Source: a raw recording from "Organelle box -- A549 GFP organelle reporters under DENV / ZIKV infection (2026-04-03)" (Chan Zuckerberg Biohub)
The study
Live A549 human lung adenocarcinoma cells, each well carrying one GFP-tagged organelle marker, were imaged in 3D on a spinning-disk confocal in two uninfected wells, a Dengue-virus well and a Zika-virus well. The collection allows organelle and cell appearance to be compared across these conditions over time.

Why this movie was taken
It is one of 9 fields from Zika well D2 with this marker; it was not chosen for what it shows and may be uneventful. Left: GFP-tagged NCLN, an endoplasmic reticulum marker, as a maximum projection that may not span the cells' whole depth (gamma 0.7, fixed contrast, brightest parts can saturate). Right: label-free phase, one plane, reconstructed from brightfield. There are only 4 frames, at 0, 6, 12 and 18 h after the first; filming began a few hours after virus was added, exact delay and dose not given. Scale 0.352 µm per pixel. No channel reports which cells are infected. Cells can move, divide or detach unseen between frames. Bleaching, drift and focus are uncorrected. Fields of one well may overlap and are not independent replicates.

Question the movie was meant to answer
In a Zika-virus-exposed well, do the NCLN-GFP signal's brightness or distribution, or the cells' shape, number or arrangement, change over 18 h, and how does this compare with uninfected and Dengue wells?

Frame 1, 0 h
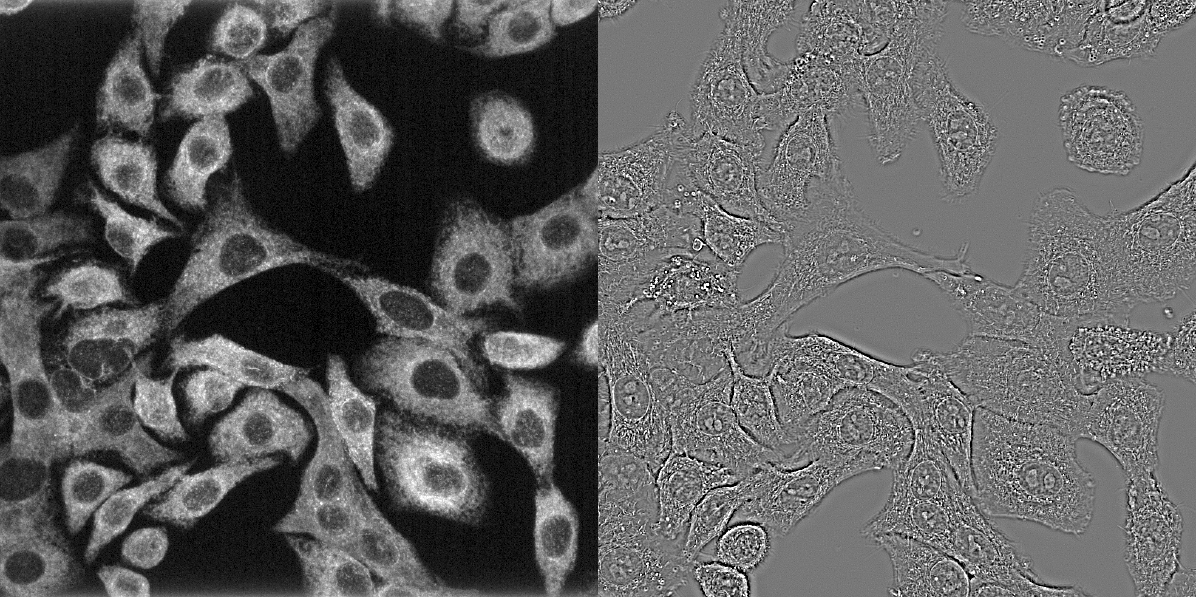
These A549 cells carry GFP on NCLN (nicalin), an ER membrane protein that other work places with NOMO and TMEM147 in the translocon machinery that helps insert multi-spanning membrane proteins. The marker therefore traces the membrane where Zika's polyprotein is made and threaded. In other studies, flaviviruses remodel this ER into replication vesicles, often gathered beside the nucleus, and Zika can cause ER-derived vacuoles and cell death. The experiment asks whether ER distribution or cell state shifts in this way over 18 h.

At this first time point, already some hours after virus was added, most cells look intact and adherent. They form a loose, subconfluent sheet with open gaps, and many are spread or spindle-shaped with long processes. NCLN fills the cytoplasm as a fine mesh, densest around the nucleus and thinning toward the edges; nuclei are dark, with faint signal probably from ER above or below them. Compact cells tend to look brighter, plausibly because their ER is stacked thicker in projection, though expression may also differ. A few are rounded or coarsely granular in phase, and one cell in the crowded left-hand group has several dark, rimmed compartments, either lobed nuclei or vacuoles. Without an infection marker, none of this can be assigned to Zika.

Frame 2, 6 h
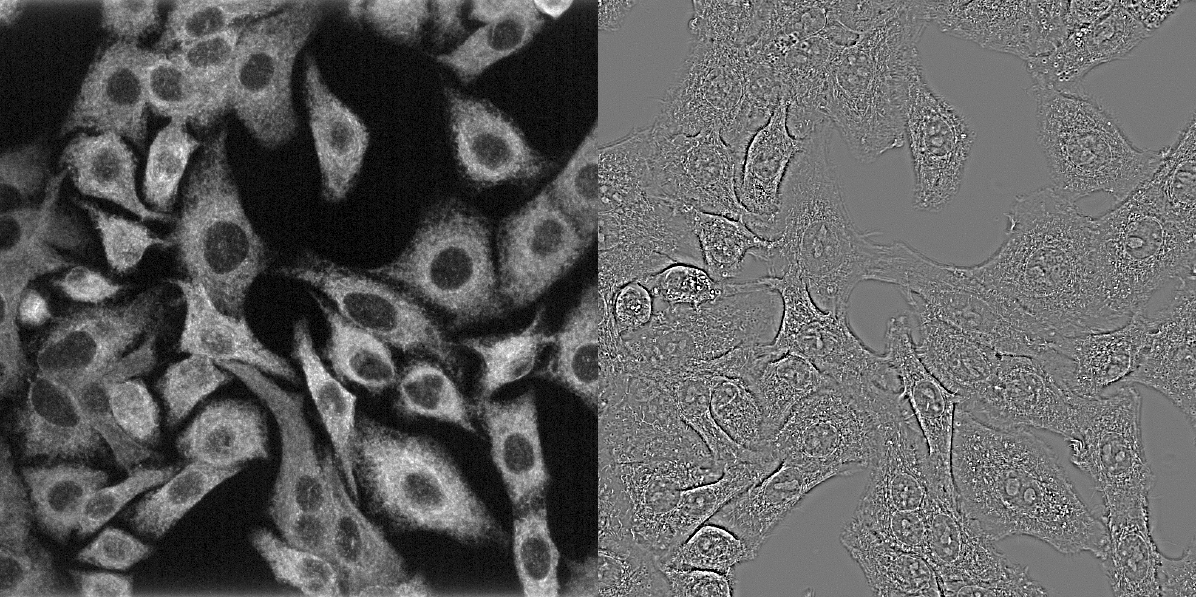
The cells are mostly behaving like a motile, growing epithelial culture, with no field-wide ER collapse. In the centre, one large, flat cell has been replaced by two compact neighbours with brighter NCLN around smaller nuclei. This probably reflects a division between frames, though migration could also explain it. Their brightness fits ER packed into less spread cells and need not mean more NCLN. In both, the nucleus already sits off-centre toward the presumed sister and most ER lies on the opposite side, an arrangement that daughters of a recent division could share.

Above them, the large triangular cell has drawn in its ER-filled arm and reoriented, although phase still shows a thin, NCLN-poor sheet spanning that margin. With neighbours moving in, the opening has shrunk from about 970 to 210 µm². The isolated rounded cell at upper right appears to have spread into a polygon, so its earlier shape was probably reversible rather than a sign of death. In the crowded left-hand group, the lobed dark compartments have been succeeded by two large, smooth nuclei, which favours nuclei over vacuoles. Of two strongly refractile cells there, one was already granular at 0 h; the smaller could be stressed, recently divided or loosely attached.

NCLN remains a perinuclear mesh thinning outward in most cells, without widespread vacuoles. Zika remodelling could still be below this resolution, or few cells may be infected.

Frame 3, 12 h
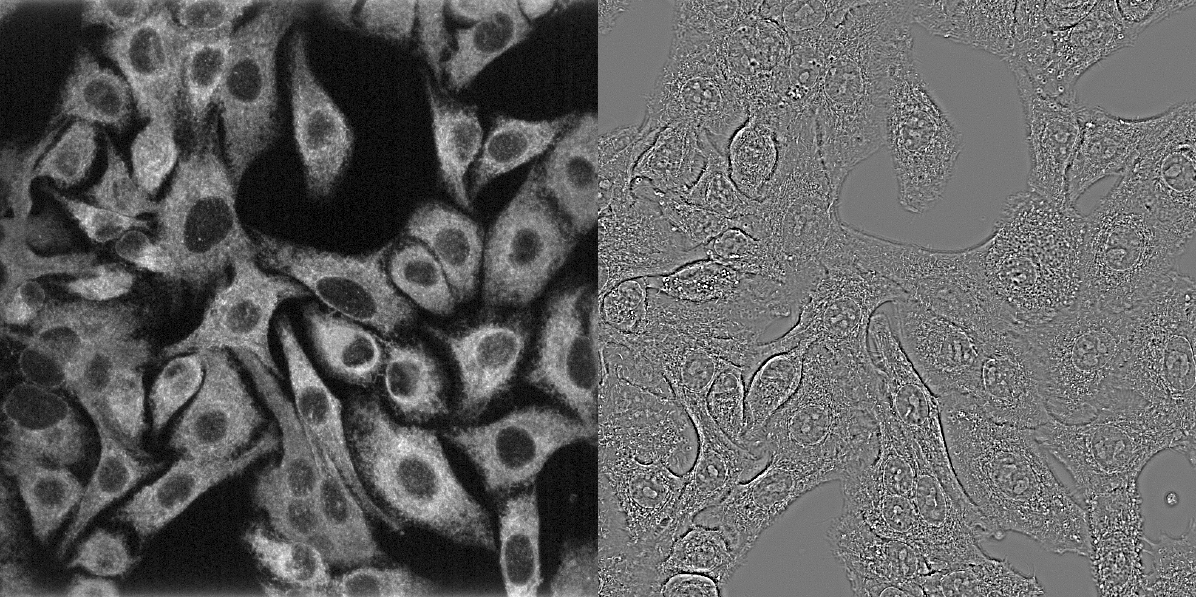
The culture is still proliferating and closing its gaps, so any infection here has not stopped cell division or movement across the field. Two single cells have each given way to a pair of smaller neighbours: the large round-nucleated cell bordering the upper gap, and the isolated polygonal cell above it. Both are probably divisions completed unseen. The star-shaped cell and its neighbours have filled the central opening, while the upper gap has shrunk and gained a smooth, concave edge.

The new pairs have an ordinary NCLN mesh, and the first pair is about as bright as its presumed parent, so division alone need not give bright cells. The compact central pair from 6 h instead keeps dense NCLN around off-centre nuclei, with most ER still on the side away from the presumed sister. The left cell's mass now looks more even than a mesh, and the right cell adds a bright rim along the sister-facing side of its nucleus. Zika-related ER gathering could look like this, but so could ER crowded by a displaced nucleus in a thick cell.

Nearby, the bright angular cell has spread, exposing its nucleus. Elsewhere the ER stays reticular, without widespread vacuolation or cell loss.

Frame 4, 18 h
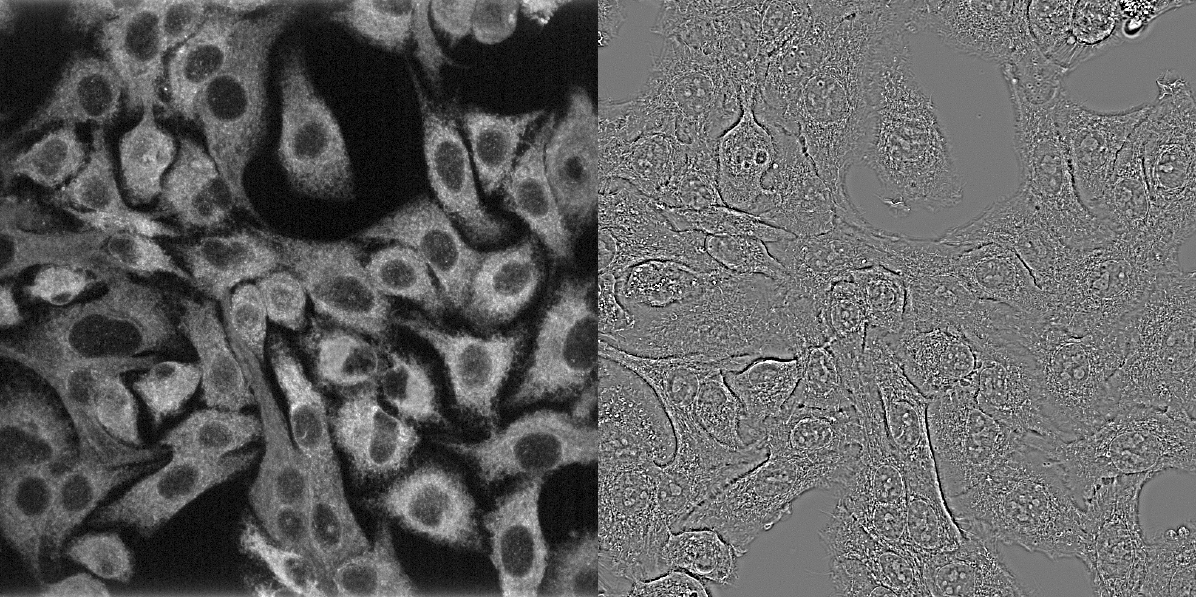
The central pair now shows the most infection-like change in this movie: in both cells NCLN-labelled ER has become a dense, almost featureless mass on one side of the nucleus, and the nuclei look flattened or notched against it. The masses lie on the same sides, away from the presumed sister, where ER was already concentrated, so the change is smoothing and compaction more than a move. In other work, mature Zika viroplasms gather most ER into one compartment beside a concave, bean-shaped nucleus (PMC8699624). Infection is therefore plausible, but neither virus nor replication vesicles are visible, and ER crowded by a displaced nucleus in a thick cell remains possible.

A third neighbour, probably a daughter of the large spread cell below, also has a bent nucleus, but its dense ER is still granular. The formerly triangular cell has given way to two smaller cells, probably daughters, whose nuclei are notched or bilobed beside ordinary ER. Nuclear shape alone is therefore a weak sign of infection.

Elsewhere the ER remains reticular and the sheet stays populated. The star-shaped cell has been replaced by two small rounded cells, probably new daughters. At the upper-right edge, where cells had been flat, rounded, refractile cells beside bright material could be dying or dividing.

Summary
NCLN-GFP marks the ER membrane where, from other work, Zika's polyprotein is made and replication vesicles form. At 0 h, already hours after virus was added, most A549 cells were adherent in a gapped sheet, with a perinuclear ER mesh thinning outward. By 6 h, cells had moved and narrowed a gap, an isolated rounded cell had probably spread, and a compact, brighter pair with one-sided ER stood where one large central cell had been. By 12 h the central gap had filled and two more single cells had each given way to pairs, so proliferation probably continued. By 18 h the central pair's ER had become dense, smooth masses beside flattened or notched nuclei, while most other cells kept an ordinary mesh. Three more cells had probably divided, and refractile cells at the upper-right edge may have been dying or dividing. Cell-free area fell from about 21% to 9%; no widespread vacuolation or cell loss was visible.

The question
Partly answered. Distribution changed locally: the central pair's ER was one-sided from 6 h and smooth and compact by 18 h. This resembles the single ER compartment beside a bean-shaped nucleus described in Zika infection (PMC8699624), but no marker shows infection. Mean NCLN signal in cell-covered area fell about 13% over 18 h, against 14–19% in three uninfected fields, so the fall is not Zika-specific; bleaching or spreading could contribute. Cell shape and arrangement changed as cells moved, spread and probably divided, as uninfected cells also did. By eye, smooth ER masses against indented nuclei also appeared in a second Zika field, which had vacuolated cells as well, and in several cells of one Dengue field. The uninfected fields showed off-centre nuclei, one-sided ER and some notched nuclei, but no equally clear smooth mass. This suggests a virus-associated change not unique to Zika. With five comparison fields, mostly sparser in the uninfected wells, and no blinded scoring, it is not a test.

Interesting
1. The compact pair, probably sisters, developed similar ER masses (12–18 h), both facing away from each other. They may have inherited infection from one mother, been infected separately, or share a noninfectious state. Confidence is low. Frequent imaging for lineage, then envelope or dsRNA staining, would test this.

2. Two nuclei stay side by side in the long lower-central cell from 0 to 18 h, suggesting a binucleate cell; a third nearby may belong to a neighbour. A very large, lobed nucleus appears in the left-hand group. Cells that look binucleate or lobed also occur in an uninfected well, so infection is not needed to explain them. Confidence is moderate for clustering, low for shared cytoplasm. Membrane and DNA labels would decide.

3. The upper gap gains a smooth, concave edge by 12–18 h, bordered by thin, stretched cells. This could reflect actomyosin tension along a shared margin. The shape is clear, but the mechanism is a guess. Actin and myosin imaging, with laser cutting or myosin inhibition, would test it.

